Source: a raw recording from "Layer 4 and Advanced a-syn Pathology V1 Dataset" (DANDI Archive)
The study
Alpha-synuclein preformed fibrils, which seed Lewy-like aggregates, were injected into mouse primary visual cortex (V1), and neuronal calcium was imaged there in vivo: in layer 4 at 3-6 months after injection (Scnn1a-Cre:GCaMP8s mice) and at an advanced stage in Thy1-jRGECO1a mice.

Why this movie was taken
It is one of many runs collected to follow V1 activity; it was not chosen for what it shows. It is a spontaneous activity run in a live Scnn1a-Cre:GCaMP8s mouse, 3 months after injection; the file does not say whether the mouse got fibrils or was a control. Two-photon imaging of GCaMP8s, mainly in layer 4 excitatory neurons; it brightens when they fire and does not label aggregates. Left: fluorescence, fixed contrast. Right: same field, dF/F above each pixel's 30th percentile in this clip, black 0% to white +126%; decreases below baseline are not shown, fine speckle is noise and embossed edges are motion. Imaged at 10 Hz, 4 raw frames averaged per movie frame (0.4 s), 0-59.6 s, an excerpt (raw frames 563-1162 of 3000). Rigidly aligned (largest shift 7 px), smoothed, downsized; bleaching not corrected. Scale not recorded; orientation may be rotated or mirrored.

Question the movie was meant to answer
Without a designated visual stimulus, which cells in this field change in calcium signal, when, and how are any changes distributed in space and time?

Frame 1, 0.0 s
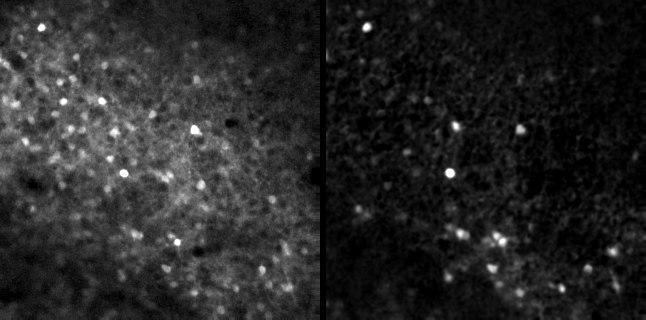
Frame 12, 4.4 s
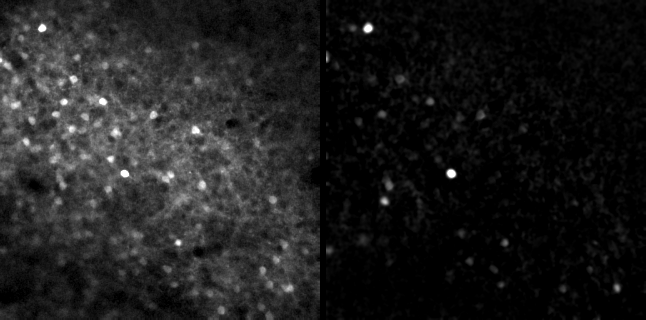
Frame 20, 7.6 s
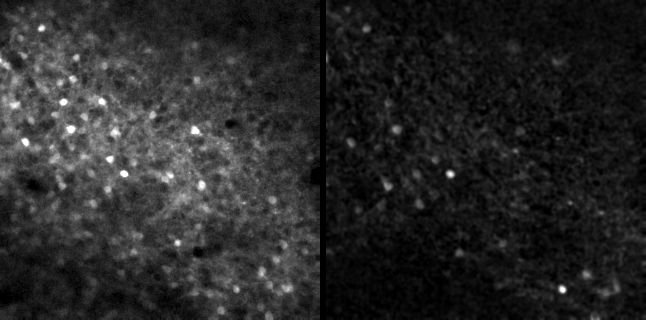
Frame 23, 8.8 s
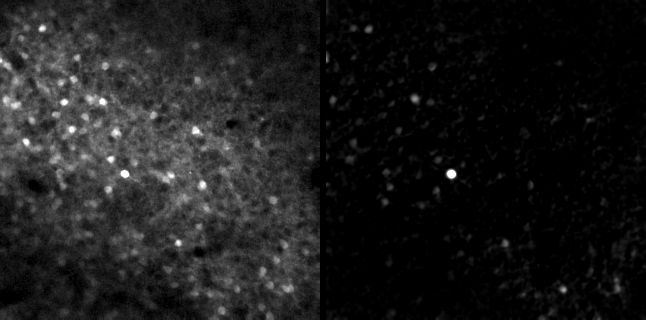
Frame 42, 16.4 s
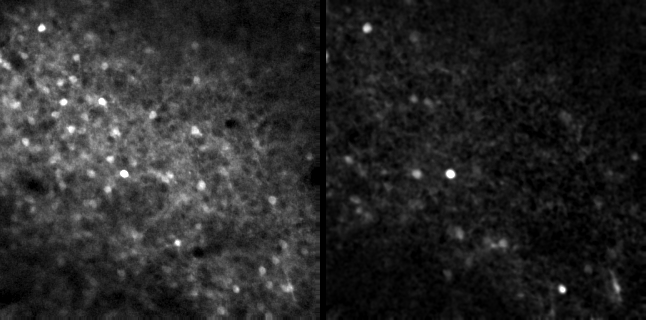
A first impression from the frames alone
The same clustered group of neurons active at the start reappears together at about 15-21 s. Seen: at 0.0 s about a dozen lower-band somata are raised together. They fade by 4.4 s and are nearly absent at 8.8-13.6 s. At 15.2-21.2 s signals return at matching positions: the lower-band neuron, the adjacent pair, a cell beneath the pair, a cell above the lower end and the lower-end burster. The notes describe the two periods separately and do not say that membership repeats. Known: cortical spontaneous activity can recur in ensembles. Inference: these cells may share recurrent or thalamic input and form a local assembly, with amplitudes that differ between recurrences (the burster and lower-band neuron dominate the second). The group does not clearly return after the 22.4-23.6 s displacement, so a change of network state and a slightly different plane are both possible.

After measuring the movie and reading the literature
Some early-firing neurons brighten again later
In one recording of mouse visual cortex without a designated stimulus, 9 of 15 neurons that were bright together at the start brightened again about 15-21 seconds in, but 6 did not, other cells joined, and two bouts are too few to show that these cells form a fixed group.

What failed comes first. If the question is whether these neurons came back together more than independently fluctuating neurons would, the answer before the tissue displacement is not shown: 10 of 15 coactive against a shuffled 95th percentile of 10 (p=0.19 or 0.09). A search of the whole clip for recurring sets gives p=0.07. The test on many bouts, with behaviour, could not be run.

What is seen is an overlap in membership. Fifteen lower-field neurons are bright in the first 1.6 s. Nearly all fade by 13-14 s, and 9 of 15 then rise again at 15-21 s, against 1 of 104 cells quiet at the start. Many of those 104 never fire, so the fairer comparison is among cells that fire later at all: 9 of 10 members against 7 of 76 others. Merging close neighbours leaves 6 of 11, and only 6 of 15 rise strongly. Neuropil subtraction does not remove it and spots beside the cells stay flat.

It is not 'the same group'. Six members do not return by this criterion. The conspicuous pair keeps its right cell but changes its left one, to a neighbour 10 px away; the cell directly beneath stays silent. Return is spread over about 5 s and the burster fires an additional bout alone. Eleven of 24 cells rising in the second bout lie elsewhere, and those risers are not clustered.

Focus drift is unlikely to make both bouts: structure away from active cells is in the same position on the displacement axis at start, quiet and return, and members change both ways during the displacement. The silence afterwards is less certain. The image recovers and two cells reappear at 56-60 s, but a 6% fall in members' soma contrast leaves a small focus change or a change of state open.

In other movies the same cells could not be followed. By the same rule, 1 of 3 testable movies, from the same mouse, has a comparable half-return (10 of 20), at one of 21 start times searched.

The likeliest account is slow spontaneous drive recruiting partly overlapping cells; shared input is inferred, not tested. Recurring ensembles with incomplete membership are known in layer 2/3 of mouse visual cortex (PMC8376248). The record does not state this mouse's treatment, so nothing here concerns synuclein.

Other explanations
1. Cells more active throughout the first 22 s, drifting in and out independently (about 12%). For: joint timing before the displacement does not beat shifts (p=0.09-0.19). Against: detrended pair correlation and the activity-matched comparison.
2. A discrete local recurrent or thalamic assembly (about 10%). For: compact start group and strong overlap. Against: 6/15 missing, staggered return, swapped pair member, unclustered second-bout risers, search-corrected p=0.07.
3. Focus drift producing both bouts (about 5%). Against: on the plane-change axis (quiet 0, displaced 1) start is -0.02 and return 0.01-0.02; members move both ways on displacement (cell 1 -0.50, cell 5 +1.51); rank correlation of return with displacement -0.14, p=0.11. Caveat: only one direction of axial change was sampled and 258 active cells were masked.
4. Neuropil or overlap of neighbours (about 3%). Against: coefficients up to 1.3, pseudo-cells, and 6/11 after merging neighbours.
Later silence: state change or slight focus change are both open. The projection recovers to 0.00-0.06 and cells 4 and 9 brighten at 56-60 s, but members' baseline soma contrast is 6% lower afterwards while non-members' is 2% higher.

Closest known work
Nearest: PMC8376248, Long-term stability of cortical ensembles (opened, passages read). Same: recurring coactive groups in spontaneous activity of mouse visual cortex, partly retained membership, circular-shift surrogates. Differs: layer 2/3, six mice, 5-minute sessions followed for weeks. What is left as new here: only one anecdote in layer 4-targeted neurons, two bouts, not enough to stand as a finding. PMC8643497 (opened, passages read): fibril seeding raised pairwise correlation in S1 layer 2/3 during whisking, not in stationary epochs; no recurring-set analysis. PMC5030095 (abstract only, a check, not opened): locomotion effects in V1 layers 2/3 and 4. PMC6737089 (abstract only, a check, not opened): coordinated population activity in layers 4 and 2/3 of auditory cortex.

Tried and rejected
Template-similarity p<0.001 is not used: its window began in the decay of the first bout, where its maximum (frame 9) lies. Start-return rank correlation of 0.61, or 0.52 with separate quiet references, is not used: both changes are measured from one trough, and shuffles searched in the same way reach about 0.65. The 1/104 and 1.6-expected comparisons are flattered by inactive cells, hence the activity-matched test in a check. Could not be run: all 3000 raw frames, spike deconvolution, behaviour, receptive fields, a z-stack.
Could processing have made it? The 0.4 s averaging, smoothing and 8-bit display cannot create separated brightening of some somata and not others, but they hide spike timing. Some bright pixels clip (0.01-0.2%), flattening cells 0 and 3 and possibly others. The excerpt cuts off the first bout's onset and sets how many bouts can be counted. The 30th-percentile baseline is mostly set by the quiet period after the displacement, so a small focus change would bias early dF/F upward; the rise from quiet interval to return does not depend on that. A single plane leaves axial motion untracked. Rigid alignment residuals are at most 0.55 px.

